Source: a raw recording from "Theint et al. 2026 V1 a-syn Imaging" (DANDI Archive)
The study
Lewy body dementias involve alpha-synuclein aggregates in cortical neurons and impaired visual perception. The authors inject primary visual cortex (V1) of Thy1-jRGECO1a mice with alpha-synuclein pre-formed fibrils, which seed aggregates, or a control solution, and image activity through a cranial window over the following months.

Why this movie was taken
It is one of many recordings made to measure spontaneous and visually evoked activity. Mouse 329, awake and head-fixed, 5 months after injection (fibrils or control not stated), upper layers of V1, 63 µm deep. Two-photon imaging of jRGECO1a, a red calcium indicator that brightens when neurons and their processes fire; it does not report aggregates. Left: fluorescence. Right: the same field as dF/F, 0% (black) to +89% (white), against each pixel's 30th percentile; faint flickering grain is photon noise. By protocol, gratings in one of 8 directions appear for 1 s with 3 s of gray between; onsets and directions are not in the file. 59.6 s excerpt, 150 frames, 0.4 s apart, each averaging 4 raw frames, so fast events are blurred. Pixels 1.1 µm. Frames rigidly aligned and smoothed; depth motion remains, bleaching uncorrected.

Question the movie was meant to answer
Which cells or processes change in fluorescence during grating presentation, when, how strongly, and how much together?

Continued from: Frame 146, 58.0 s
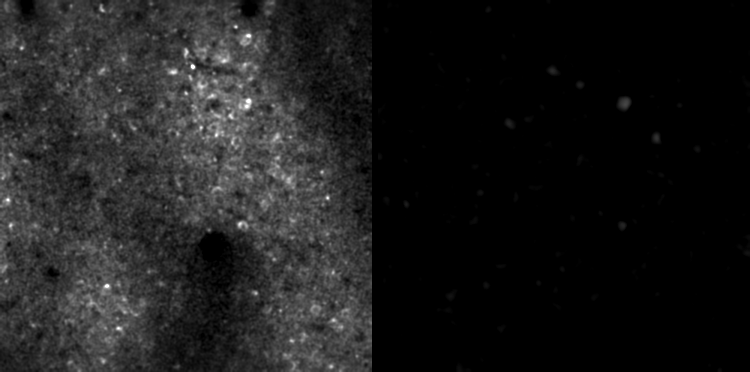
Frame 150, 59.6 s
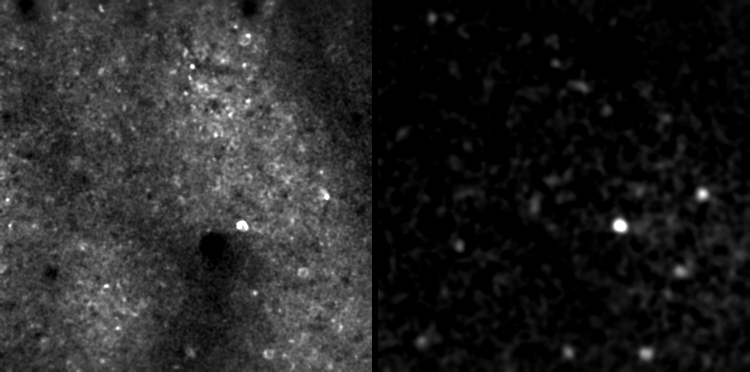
The shoulder cell builds up calcium progressively as the network leaves its near-silence, in one of the clearest single-cell bouts of the recording. Its soma, resolved throughout, climbs in every frame from barely raised at 58.0 s to intensely bright at 59.2 and 59.6 s, where it reaches the top of the scale. A rise lasting over a second fits continued spiking, with each burst adding calcium before the last is cleared. Its steady climb while its surroundings change makes motion an unlikely main cause.

Other cells join only briefly. A central ring is raised at 58.8 s alone. The shoulder cell's close neighbour brightens at 59.2 s alone, exactly 20 s, or five grating cycles, after its appearance at 39.2 s, so it too keeps to one point in a 4 s cycle. At 59.6 s a right-sided cell that was also strong at 10.0 and 16.4 s brightens strongly, with weaker lower-right, bottom-edge and lower-left sites. The field shifts sideways by a fraction of a micrometre at 59.2 s and fine structure changes a little, so the weakest of these sites may partly reflect motion.

The neuropil recovers only weakly. The recording ends mid-bout, and without grating onsets, visual drive and spontaneous firing can be separated only by such timing.

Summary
In superficial V1, jRGECO1a reports calcium entering neurons as they spike. Each soma brightens during a bout and dims as calcium is cleared, with a half-decay of 110–180 ms in these mice (PMC6181368), while the neuropil pools signal from many axons and dendrites. Throughout the minute, small, changing sets of neurons are active against a mostly quiet background. The shoulder cell beside the vessel is by far the most active: it fires for about 3 s from 4.8 s, then in a dozen or more further bouts, including 10.0, 14.4, 18.0, 24.8, 30.4–31.6, 45.6–47.2 s and a climb to the end at 59.6 s. Other strong bouts include 16.0–17.6 s (lower left and top edge), 41.2 s (upper central ring) and 42.4 s (lower-left cell). Broader groupings of discrete sites appear near 0.8–1.2, 10.0, 12.0, 16.8, 39.2, 43.2 and 51.6 s. The neuropil rises most at 12.0 s (17%), 2.4 s (15%), 38.4 s (13%) and 42.4 s (11%), and for longest at 50.4–52.0 s; it is lowest near 23, 32.4, 48.8 and 58.0 s. Its abrupt falls are within the indicator's speed, and resting rings and puncta hold their outlines through almost all of them, so depth motion explains little. Clear structural disturbance is confined to a few frames, such as 31.2, 35.2 and 59.2 s.

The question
The movie answers this partly. It shows which cells change, when and how strongly: most rises are moderate, and about a dozen sites reach the top of the +89% scale, so their true peaks are hidden. Bouts last from under 0.4 s to about 3 s. Activity is mostly sparse and staggered, with groupings of about ten sites at most. Onsets are missing, but two cells carry a 4.0 s rhythm at the same phase. One lower-left cell brightens near 6.8, 14.8, 18.8, 23.2, 35.2, 47.2 and 55.2 s, and the shoulder cell's close neighbour at 3.6, 15.2, 35.2, 39.2 and 59.2 s. They skip many cycles, as direction-tuned cells would, and are the best candidates for grating responses; the evidence is strong for the first and moderate for the second. The shoulder cell shows only a weak tendency. The neuropil does not follow the cycle, although it clearly does in another recording from this mouse at 36 µm. With the treatment unstated, nothing here bears on fibril effects.

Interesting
1. A few cells keep 4 s timing while the rest do not. The two timed cells could be direction-tuned responders among mainly spontaneous activity. I am fairly confident of the timing in the lower-left cell. Test: align to recorded onsets and directions, and ask whether each skipped cycle was a non-preferred direction.

2. The shoulder cell is raised in about a quarter of all frames, while its neighbour 15 µm away fires rarely. It could be broadly tuned, state-driven or unusually excitable. I am confident of the difference. Mouse V1 is known to intermix preferences with only weak clustering (PMC4974656), so separate tuning could explain it. Test: compare tuning and spontaneous rates in the same pair with and without gratings.

3. Neuropil brightens widely while few somata do (38.4 and 50.4 s). This could be incoming axonal or dendritic activity linked to arousal or movement. Confidence is moderate, since overall brightness changes remain possible. Test: record pupil and running, and image an axon-targeted indicator with a static reference colour.

